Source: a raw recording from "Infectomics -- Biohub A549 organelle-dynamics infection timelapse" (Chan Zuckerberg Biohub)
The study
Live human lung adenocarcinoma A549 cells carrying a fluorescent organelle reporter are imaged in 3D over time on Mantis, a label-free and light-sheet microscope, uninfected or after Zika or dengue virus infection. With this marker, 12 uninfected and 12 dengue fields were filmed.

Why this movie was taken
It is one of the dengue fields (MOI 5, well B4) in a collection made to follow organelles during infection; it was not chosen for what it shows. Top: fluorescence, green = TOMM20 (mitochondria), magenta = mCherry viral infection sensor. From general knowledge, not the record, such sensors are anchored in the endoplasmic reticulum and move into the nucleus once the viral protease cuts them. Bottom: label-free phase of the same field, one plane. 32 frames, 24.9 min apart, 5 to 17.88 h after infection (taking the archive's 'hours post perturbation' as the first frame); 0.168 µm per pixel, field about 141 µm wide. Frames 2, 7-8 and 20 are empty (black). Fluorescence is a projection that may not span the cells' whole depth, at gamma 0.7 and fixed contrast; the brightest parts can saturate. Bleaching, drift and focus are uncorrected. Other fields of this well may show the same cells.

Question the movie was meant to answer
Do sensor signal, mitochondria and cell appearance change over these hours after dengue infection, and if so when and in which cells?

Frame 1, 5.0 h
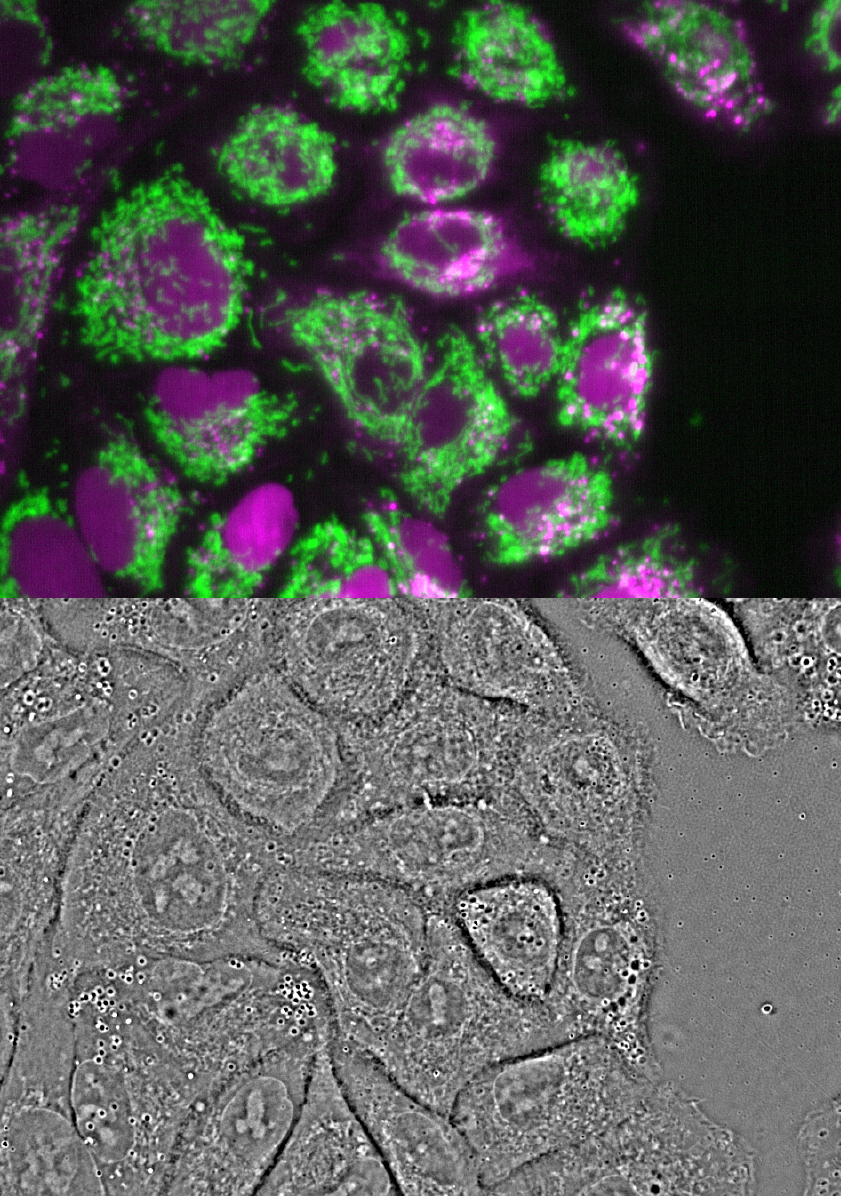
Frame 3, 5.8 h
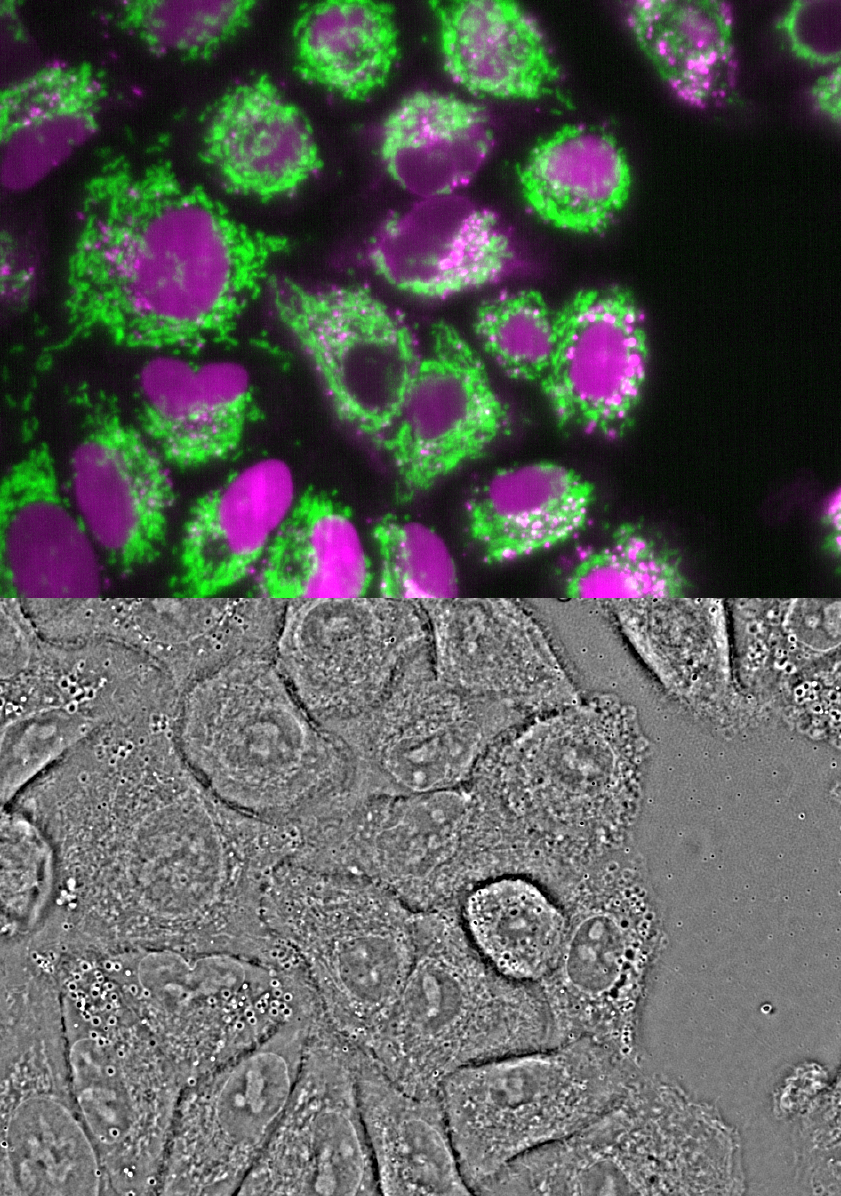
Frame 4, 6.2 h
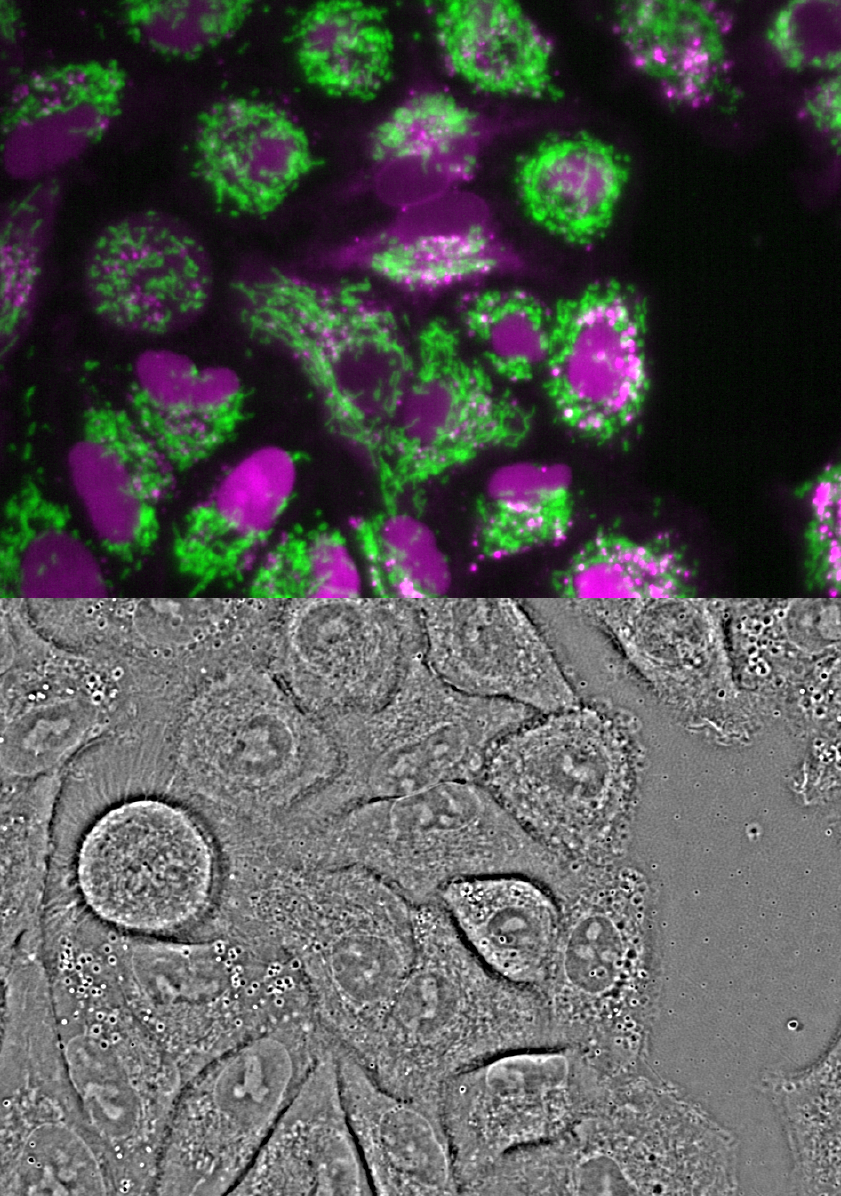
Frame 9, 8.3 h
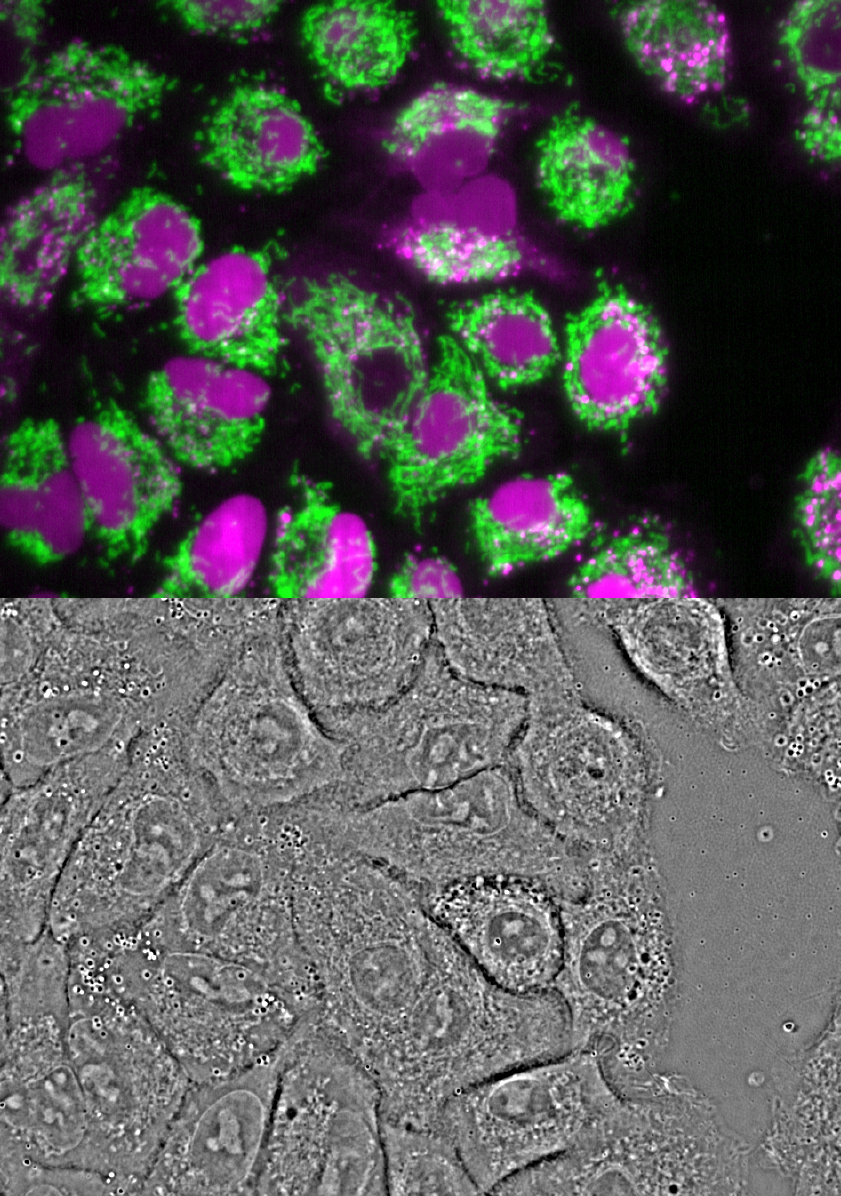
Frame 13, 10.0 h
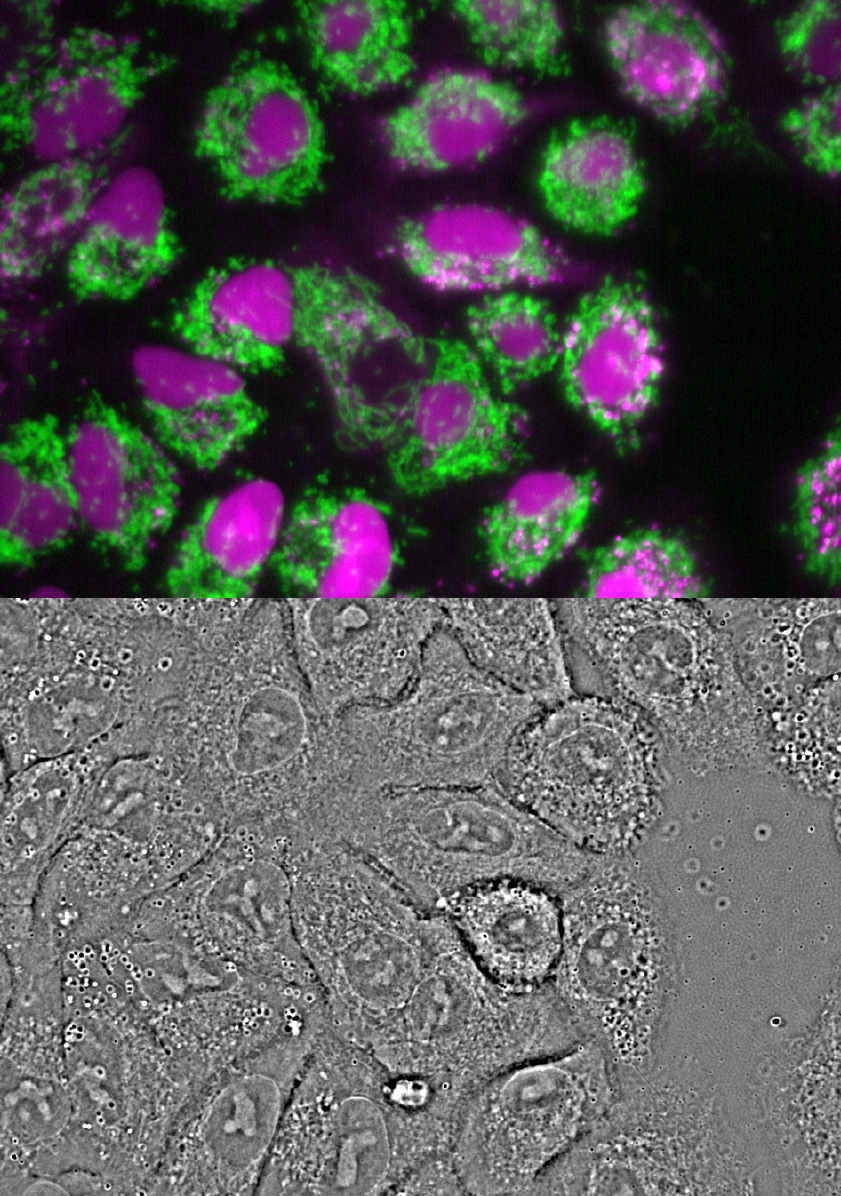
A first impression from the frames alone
One cell combines a sensor-free nucleus, long mitochondrial filaments and paler TOMM20 throughout. Seen: the nucleus stays dark for 13 h while touching neighbours have filled nuclei. The same cell has the most filamentous network and its TOMM20 looks fainter than in adjacent cells, especially from about 9 h. The notes treat the dark nucleus and the threads, but not that both reporters are low together. Inference: a generally low-expressing cell would explain both signals without resistance to infection, whereas a real uninfected state would tie filament form to absence of viral protease. A flatter cell would also look paler and show threads more clearly. One cell cannot separate these.

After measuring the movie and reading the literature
One dengue-exposed cell keeps its infection sensor uncut
In dishes where nearly every cell's dengue sensor has moved into the nucleus, 2 of 49 measured cells keep it outside, as uninfected cells do; the one in this film has a normal amount of sensor and unusually thread-like mitochondria, but nothing measured ties the threads to the lack of infection signal.

Two decisive tests could not be run: staining for viral protein, and measuring cell height. What follows is about sensor distribution and texture, not proven infection state.

Flavivirus sensors of this type sit on the endoplasmic reticulum until the viral protease frees them to enter the nucleus (PMC9640912). The first reader saw one cell with a dark nucleus, thread-like mitochondria and faint TOMM20, and proposed that both reporters may simply be low.

Raising the sensor gain changes that reading. The cell holds a diffuse cytoplasmic pool with puncta, while neighbours with filled nuclei have emptied cytoplasm. Its diffuse sensor ranks 16/17 and 17/17 in the field at frames 16 and 32 and matches uninfected controls; its nucleus-to-cytoplasm ratio is 0.93, against about 1.5 in controls and 18 in dengue fields. Of four cells with low ratios at 5 h, three converted by frame 16 and this one never did; the touching neighbour converted by about 8 h. So the sensor is uncut rather than missing, most likely because the cell is uninfected or infection stalled. Its total sensor is low for its field but normal for uninfected cells.

The threads are real by texture: most aligned of six cells in 22 of 28 frames, and beyond nearly all uninfected cells. Skeleton lengths agree less well. The faintness is weaker: 0.77 of neighbours from 8 to 12.5 h, 0.87-0.89 otherwise, and among the brighter cells at the end. 'Throughout' is wrong.

Are the traits linked? Only 2 of 49 measured dengue-field cells are uncut at frame 16, both in well B4. The second is much paler and genuinely poor in both reporters, which does fit the reader's low-expression idea for that cell; it is not unusually threaded at mid-film but is more so at the end. Uninfected cells (29) are no more thread-like than dengue-field cells (49), and no field-frame gives a significant correlation of thread texture with nuclear sensor or TOMM20, though one reaches p=0.07 and each has only 11-20 cells. The converting neighbour shows no clear fragmentation. Coincidence plus cell shape is the better bet, not a demonstrated fact. Projection could contribute to both pallor and apparent threads, but hardly to the sensor pattern.

Dengue protease can fragment A549 mitochondria by cutting mitofusins (PMC4696832); these films to 18 h do not show it. Negative A549 cells at high dose are documented (about 40% at MOI 10, PMC4697809). No source paper exists. Staining tracked cells for NS3 or double-stranded RNA, and the 3D stack, would decide.

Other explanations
1. Generally low-expressing cell. T: cytoplasmic sensor ranks 16/17 and 17/17 and is at control level; 48% of control cells have lower TOMM20 than T at frame 16. But D does fit it: total sensor 0.696 and TOMM20 0.151, both lowest of 20, with total sensor at or below the lowest control value (0.707). Sensor and TOMM20 totals were unrelated in 4 of 4 control field-frames (rho -0.21 to 0.25), but in the main movie the relation was -0.57 (p=0.03) at frame 1 and +0.54 (p=0.03) at frame 32, so it is not consistently absent. About 10% for T.
2. Thread form reflects absence of viral protease (DENV protease cuts mitofusins in A549, PMC4696832). For: direction fits T, and weakly D late. Against: uninfected cells are not more thread-like; N1 shows no clear fragmentation. About 10%; effects after 18 h untested.
3. Flatter or stretched cell looks paler and more thread-like. Fits the elongated outline; height not measurable from a projection. About 50%, compatible with the best explanation. A giant cell in field_B_4_001001 with a filled nucleus looks pale and thready by eye in its outer cytoplasm, but the measurement, centred on its nuclei, does not support that: coherence rank 9/12 and 4/11, TOMM20 rank 3/12 and 7/11. It is not used as evidence.
4. Low TOMM20 reporter itself permits threads: correlation negative in 9 of 11 field-frames but never significant. About 15%.
5. Resistant (interferon-protected) rather than missed cell: no test available; about 15%.
6. Uncleavable or non-importing sensor: no test available; about 10%.

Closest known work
Nearest: PMC9640912 (opened passages): ER-anchored dengue protease sensor in U2OS, MOI 10, filmed for 20 h. Same: sensor goes to the nucleus in infected cells and does not in mock cells. Differs: onset about 8 h, half-maximum about 14 h, no mitochondria; many cells here are already nuclear at the nominal 5 h.
PMC4697809 (opened passages): DENV-2 in A549 at MOI 10 infects about 60% of cells at 24 h, and interferon responses vary strongly between cells. Same: negative cells beside infected ones at high dose in this cell line. Differs: immunostaining and reporter virus, no mitochondria.
PMC4696832 (opened passages): DENV NS2B3 cuts mitofusins in A549; short/fragmented mitochondria with active protease, tubular with dead protease. Differs: stable protease expression or 24 h and later infection.
PMC5697845 (not opened; abstract): another NS3-protease nuclear sensor.
Left as new: only the film of an uncut cell with TOMM20 in the same cell. Reports of mitochondrial elongation in dengue are recalled from memory and were not found by my searches.

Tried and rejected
First length metric (ridge threshold 0.25) detected almost no mitochondria and was discarded. The second used a lower threshold with junction-split skeletons plus orientation coherence; the skeleton is noisy in dense cells, so coherence, which recovered the visibly threaded cell, was preferred. That choice was made after seeing it rank T first. Seed U in field_B_4_000001 frame 32 was misplaced and dropped from the pooled statistics. The giant cell as a counterexample was dropped, since its measurement did not support the visual impression. Pallor-threads link: tested, not significant.

